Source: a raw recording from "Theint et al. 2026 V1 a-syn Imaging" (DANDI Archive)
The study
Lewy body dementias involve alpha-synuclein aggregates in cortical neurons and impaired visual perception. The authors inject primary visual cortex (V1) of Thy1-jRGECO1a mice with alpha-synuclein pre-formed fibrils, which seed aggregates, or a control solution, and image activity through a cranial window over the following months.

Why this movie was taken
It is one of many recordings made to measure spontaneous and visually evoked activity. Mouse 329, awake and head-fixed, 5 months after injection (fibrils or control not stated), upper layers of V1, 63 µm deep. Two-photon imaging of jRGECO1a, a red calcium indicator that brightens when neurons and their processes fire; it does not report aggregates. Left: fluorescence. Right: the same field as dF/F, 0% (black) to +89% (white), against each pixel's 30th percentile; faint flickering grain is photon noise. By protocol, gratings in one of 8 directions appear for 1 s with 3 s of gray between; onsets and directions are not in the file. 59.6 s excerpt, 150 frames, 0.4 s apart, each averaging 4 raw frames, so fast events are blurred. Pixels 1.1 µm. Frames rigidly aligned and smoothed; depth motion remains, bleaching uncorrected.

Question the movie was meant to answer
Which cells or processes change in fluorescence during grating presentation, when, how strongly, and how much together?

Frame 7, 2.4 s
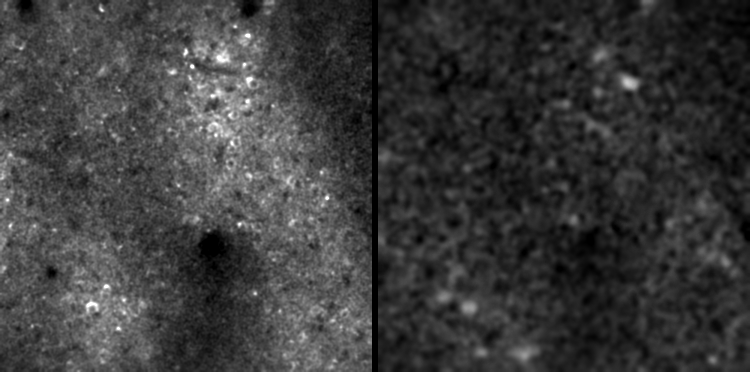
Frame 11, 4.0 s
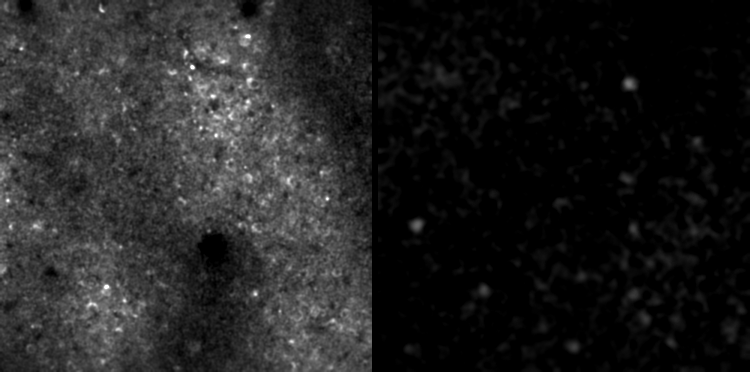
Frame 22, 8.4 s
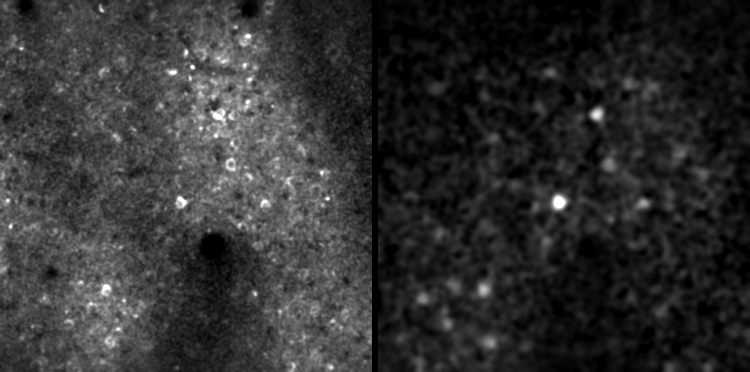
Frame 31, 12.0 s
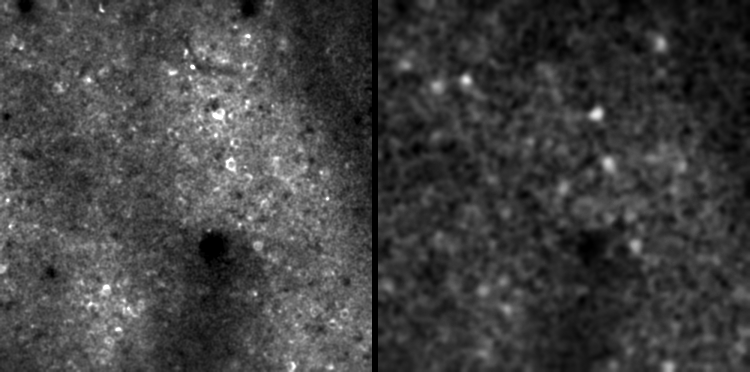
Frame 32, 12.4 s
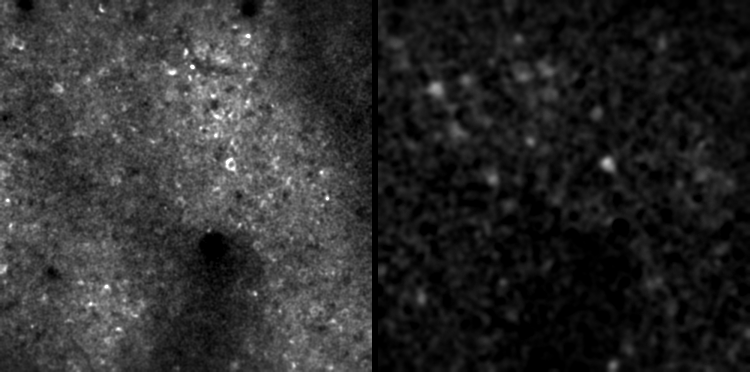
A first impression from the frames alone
Several large neuropil rises fall at one point of a 4 s cycle and precede the groupings of somata by about 0.8 s. Seen in frames and notes: broad neuropil rises occur at 2.4, 38.4, 42.4 and 50.4 s, all leaving 2.4 s when divided by 4. Three are followed 0.8 s later, as the neuropil fades or persists, by some of the broadest groupings of discrete sites (39.2, 43.2 and 51.2-51.6 s). The first is followed by a smaller group at 3.2-3.6 s. The cells already suspected of 4 s timing also brighten at this later phase. My summary said the neuropil does not follow the cycle. That may hold for an average over all cycles but miss an intermittent response present in only some. Inference: a grating, or the state change around it, may first load many processes and then recruit a few somata, but only when the network is receptive. Against this: other rises (12.0, 28.8 and 56.0 s) are off this phase, most cycles show none, and the phase was noticed after the fact.

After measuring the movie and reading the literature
Grating-timed cells do not need neuropil surges
In one minute of recording, four broad surges of diffuse fluorescence fell at the same point of a 4-second cycle and more cells brightened shortly after them, but a small group of cells kept to that cycle as a group in 15 of 15 cycles, including the 11 without such a surge.

What cannot be tested comes first. Grating onsets, running, pupil, treatment group and the raw 10 Hz frames are absent, so neither the stimulus nor the cause of the surges is identified. Averaging four raw frames hides any lead below 0.4 s; lag 0 here means within one frame. The 60 s excerpt holds only 15 cycles. Single-plane imaging leaves depth motion open: image similarity falls as neuropil rises (r = -0.59). Smoothing and the 30th-percentile baseline cannot by themselves align four surges to one phase.

The four surges are real: 10-15% above baseline, in 4 of 4 quadrants. That 4 of 4 share one phase is less compelling. They were picked afterwards, the largest rise falls elsewhere, and chance ranges from p = 0.012 to 0.61 with the definition. The whole neuropil trace shows no significant 4 s cycle (p = 0.32), though the same test finds one clearly in 4 of 5 other movies. The average step into this phase is marginal (p = 0.048). An intermittent evoked response is possible, not shown.

The reader also saw the later somata correctly. On traces that cancel brightness scaling, onsets rise from 4.2 to 8.0 over 0.8 s after the four surges, but fall from 7.2 to 3.0 after four others; sites without the 4 s rhythm do likewise, less strongly, in 3 of 4 against 0 of 4 events. This contradicts my first reading that only clocked cells caused the delay. The comparison is post hoc, and the four surges last longer than the off-phase rises.

The gating explanation does not follow. About 20 of 147 sites follow 4 s. Chosen on 14 cycles and tested on the fifteenth, a 12-site group responds in 15 of 15, at 0.80 in the 11 cycles without a named surge and 0.94 in the 4 with one (p = 0.23). An earlier, not held-out measure did give a larger response in surge cycles (p = 0.046). Reliability belongs to the group: single cells respond in 4-10 of 15 cycles, and windows at some other phases also give 12-14 of 15. Over the whole clip, somata and neuropil peak together, and they do so in 4 of 4 testable movies. The surge-then-soma sequence appears in 0 of 4.

My reading is a sparse clocked response plus a shared fluctuation. PMC5519560 already describes evoked neuropil and coherent state-dependent neuropil in V1. What remains is a clip-level detail: neuropil that follows the cycle less clearly than a few cells do. Aligning the full 150 s at 10 Hz to logged onsets would decide it.

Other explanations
Intermittent stimulus-evoked neuropil (about 22%, may coexist): for, 4 of 6-9 strong upstrokes share the phase one frame before the clocked step. Against, whole-trace p = 0.32, 11 of 15 cycles lack it, largest rise off phase.
Neuropil loading that recruits or gates somata (about 8%): for, later crest in 4 of 4 named against 0 of 4 other events, 3 of 4 in unclocked sites; permutation on the wider event set p = 0.005 all sites, 0.033 unclocked, both chosen post hoc. Against, clocked group responds in the 11 cycles without a surge; 0 of 4 replicates; on/off difference null or reversed in three (p = 0.51, 0.98, 0.78).
Motion or focus (contributor, about 5% as main cause): lateral shift at most 0.54 px; but similarity to the mean image falls with neuropil (r = -0.59; frame-to-frame -0.67), so depth motion is not excluded. Named frames 7, 97, 107 are within 1 SD, 127 is 1.5 SD low.
Monitor light leak: unlikely, the step scales with tissue brightness (2-4 units in darkest, 12-19 in brightest pixels).
Chance alignment of four rises: not excluded.

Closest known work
Nearest opened: PMC5519560 (passages): V1 L2/3 neuropil responds to gratings more reliably than cells, with coherent, state-dependent, stimulus-independent fluctuations over at least 200 um. Same: coherent neuropil, with evoked and shared parts. Differs: OGB/GCaMP6s, healthy mice. Left as new: in one clip, neuropil follows the cycle less clearly than a small group of cells, and four surges have a later soma crest; neither is established beyond this clip.
PMC6181368 (passages): Thy1-jRGECO1a soma half-decay 110-180 ms after gratings; does not treat neuropil-soma lag.
PMC8643497 (passages): fibril-seeded mice, raised pairwise correlation during whisking in S1; other area, and treatment here is unknown.
PMC4534383 (abstract in search only): shared variability in visual cortex as gain plus offset.

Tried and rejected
My first reading, that the later crest was mostly clocked cells and that unclocked cells rose at once (4.8/4.8/5.0), did not survive ratio traces (3.2/4.2/4.8) and is withdrawn.
Brightness scaling as the cause of lag 0: rejected by ratio traces and off-cell sites (r = 0.05 at lag 0); those off-cell sites have an unexplained r = 0.31 at +0.4 s in this movie on few counts (mean 1.3 sites per frame), not seen in the others.
Local neuropil around clocked cells leading the field: annulus minus global flat, 0.91, 0.91, 0.73 from 2.4 to 3.2 s.
Not testable: grating onsets, running, pupil, treatment, raw 10 Hz lag, rest of the session.

